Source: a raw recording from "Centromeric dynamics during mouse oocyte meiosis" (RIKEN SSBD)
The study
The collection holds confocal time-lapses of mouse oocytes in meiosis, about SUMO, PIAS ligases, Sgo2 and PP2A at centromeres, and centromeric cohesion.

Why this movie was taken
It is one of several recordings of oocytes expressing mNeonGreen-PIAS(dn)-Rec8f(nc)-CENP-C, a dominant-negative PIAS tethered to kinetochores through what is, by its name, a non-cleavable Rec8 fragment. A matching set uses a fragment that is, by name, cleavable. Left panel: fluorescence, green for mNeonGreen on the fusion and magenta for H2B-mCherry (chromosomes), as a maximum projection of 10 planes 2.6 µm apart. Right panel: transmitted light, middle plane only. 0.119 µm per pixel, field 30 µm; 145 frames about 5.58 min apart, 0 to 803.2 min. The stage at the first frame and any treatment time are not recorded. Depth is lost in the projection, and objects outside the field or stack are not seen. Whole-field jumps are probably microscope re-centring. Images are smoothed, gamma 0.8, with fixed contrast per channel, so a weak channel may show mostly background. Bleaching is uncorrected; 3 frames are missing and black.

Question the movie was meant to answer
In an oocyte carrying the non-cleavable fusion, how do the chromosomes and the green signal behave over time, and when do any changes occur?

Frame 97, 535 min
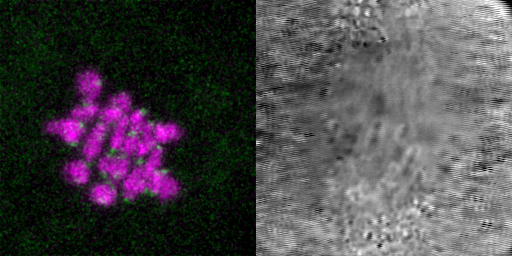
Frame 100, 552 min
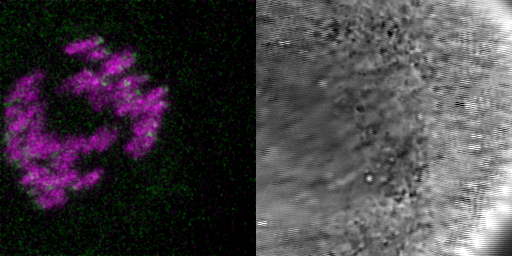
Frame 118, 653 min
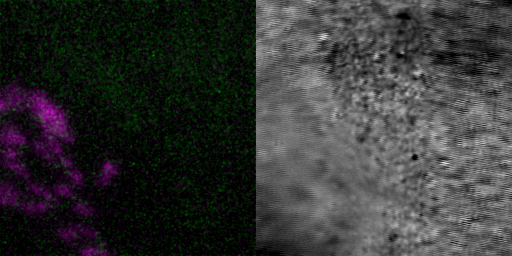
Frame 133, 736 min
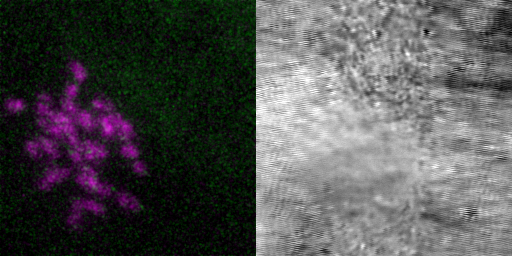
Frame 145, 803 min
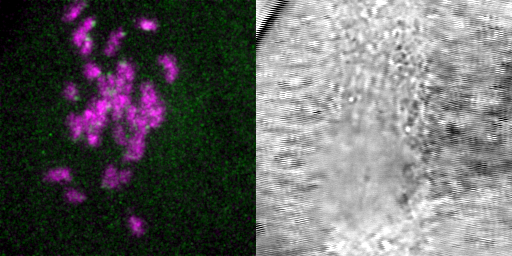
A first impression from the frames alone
The set scatters along one axis into small bodies, more than 20 dyads would give, without an orderly anaphase II. Seen: the set is loosely gathered at 753-759 min. By 803 min it is spread over about 26 µm, with separate bodies at both ends of a central cluster and several short rods bearing mNeonGreen at one end. The notes counted about 30 bodies where 20 dyads are expected, and isolated ones carry H2B closer to a single chromatid than a dyad. Known: loss of Sgo2-protected cohesion leaves homologue separation intact but frees sisters, which cannot bi-orient. Inference: PIAS(dn) at kinetochores may have weakened pericentromeric protection, so sisters parted early. Competing readings are a faulty meiosis II spindle with intact dyads, or reopened polar body chromatin. Another oocyte with the same fusion formed a compact array, so the effect is at best variable.

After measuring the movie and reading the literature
Sister chromatids come apart before meiosis II
In two of three mouse egg cells that could be judged, the first division looked normal but afterwards several bodies about half the size of a normal chromosome pair were loose at once, suggesting that sister chromatids had come apart too early, the outcome this perturbation was probably designed to test.

What is missing comes first: no chromosome spreads, no Sgo2, Rec8 or SUMO signal, and no usable control. Both cleavable movies opened failed as controls, following a polar body or losing the cell. One of the three judgeable oocytes with this fusion is unaffected.

A mouse oocyte entering meiosis II should hold 20 dyads, each two joined sister chromatids, align them and arrest until fertilised. Here meiosis I looks orderly, with anaphase at about 552 min, but the set remaining in view then spreads and forms no lasting plate.

The reader's description is largely right. From 753 to 803 min the set lengthens from 16-18 to 27.6 µm. A counter that returns 20 on 20 separated bivalents returns 27, up to 30, here, although coarser smoothing lowers this to 23. Isolated bodies carry 2.5-3.0% of the set's H2B, against 5-6% for bivalents.

Could only small dyads have escaped? By chromosome length, about one dyad in 20 should fall below 3%. Two or more such bodies are free together in 8 of 10 late frames (5 of 10 at a lower threshold), up to five at once, and in 0 of 31 frames of this oocyte's own meiosis I. Replicate L7 gives 44 of 61 against 0 of 42; compact L1 gives 0 of 51. A maximum projection raises an isolated body's share, so it works against the finding. Thus several, not demonstrably all, pairs are split.

Three points need correction. Loose bodies are present from 653-664 min, although their half-size is less secure then (3 of 12 frames, or 0 of 11). The single axis holds only for the last five frames. Absence of anaphase II is normal in an unfertilised oocyte; the missing feature is the metaphase plate.

Timing argues moderately against the reader's mechanism. Loss of Sgo2 protection frees sisters in anaphase I, but bodies look dyad-like then and half-size only after a compact interlude. This rests on three crowded frames here and on L7. Failure to maintain cohesion after anaphase I fits better; its link to SUMO is inferred from the construct.

So 2 of 3 judgeable oocytes show it; a fourth, L20, lost its set. In L7 the case rests on body size, as its count does not exceed 20.

The nearest paper opened, PMC12436617, shows single sisters at MII after a normal anaphase I, from a different cause. It cites the likely source, Ding et al. 2018, whose title already claims a post-anaphase SUMO pathway that maintains cohesion. I could not open that paper. The finding is real but very probably the intended result.

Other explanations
(1) Faulty MII spindle with intact dyads (about 7%). For: explains scatter alone. Against: several half-size bodies at once; body counts over 20 in main. It could coexist; no tubulin marker.
(2) Only small dyads escape the cluster (about 2%). Tested in a check: only about one of 20 dyads should be under 3.0%, yet 2-5 are seen together in 8 of 10 frames. Measured bivalent shares are above nominal (5.2-6.2%), so the bias runs against our reading. Frames 119-135 alone do not exclude it (0 of 11 at the lower threshold).
(3) Polar-body chromatin reopening (about 2%). Against: the set sits in a clear zone in granular cytoplasm filling the field, unlike the bounded polar body in L31; the set's identity across the field jump after frame 103 is inferred, with no membrane marker.
(4) Sisters freed already in anaphase I by Sgo2 failure (about 20%, as to timing only). Against: dyad-like units at frames 101-103; the finer-smoothing value (4.1%) and few frames leave room.
(5) Projection or display artefact (about 1%). A maximum projection hides overlapped chromatin and so raises an isolated body's apparent share, which opposes the finding; bodies at the stack edge or out of plane would be dimmed and could read small, the one route by which it might contribute. The bivalents, spread as widely, do not show it. Ratios are within frames, so bleaching and gain cancel; saturation is under 1%; the scatter frames are not black or spliced. Photodamage or over-expression cannot be excluded.

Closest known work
Nearest opened: PMC12436617 (passages). Same: single sisters at MII after a normal anaphase I into dyads, in mouse oocytes. Different: caused by failure to re-inhibit separase, and shown on spreads. Left as new relative to it: only a live view in two oocytes of loose half-size bodies under a different perturbation, which the source paper very probably already covers.
Ding et al. 2018 (no PMC id found, not opened; title and citing sentence only): same process by title; construct and figure match inferred.
PMC5612927 (opened by passages): without Sgo2, sisters fall apart in anaphase I; Mps1 inhibition gives single sisters. Earlier timing, different cause.
PMC8013787 (opened by passages): normal MII oocytes hold 20 dyads, converted to chromatids on activation.
PMC8629431 (opened by passages): Rec8 cleavage and loss of co-orientation; no SUMO passage returned.
PMC9194678 (opened by passages): SUMO and PML in oocytes; only cites Ding.
PMC5454377 (abstract opening only): age-related sister separation in MII.

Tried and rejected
A strict shape and size filter gave almost no meiosis I calibration in main; replaced by a looser filter, then by a per-frame count without any shape filter. The pooled p values of a check are not used, since frames repeat the same bodies. Absolute counts depend on smoothing, so only same-setting comparisons are used; L7's count is not above 20 at standard smoothing. Watershed shares were dropped as independent evidence because they follow the count. Green spots per body were not counted: weak signal, and one green end is uninformative. L31 and L42 failed as controls.

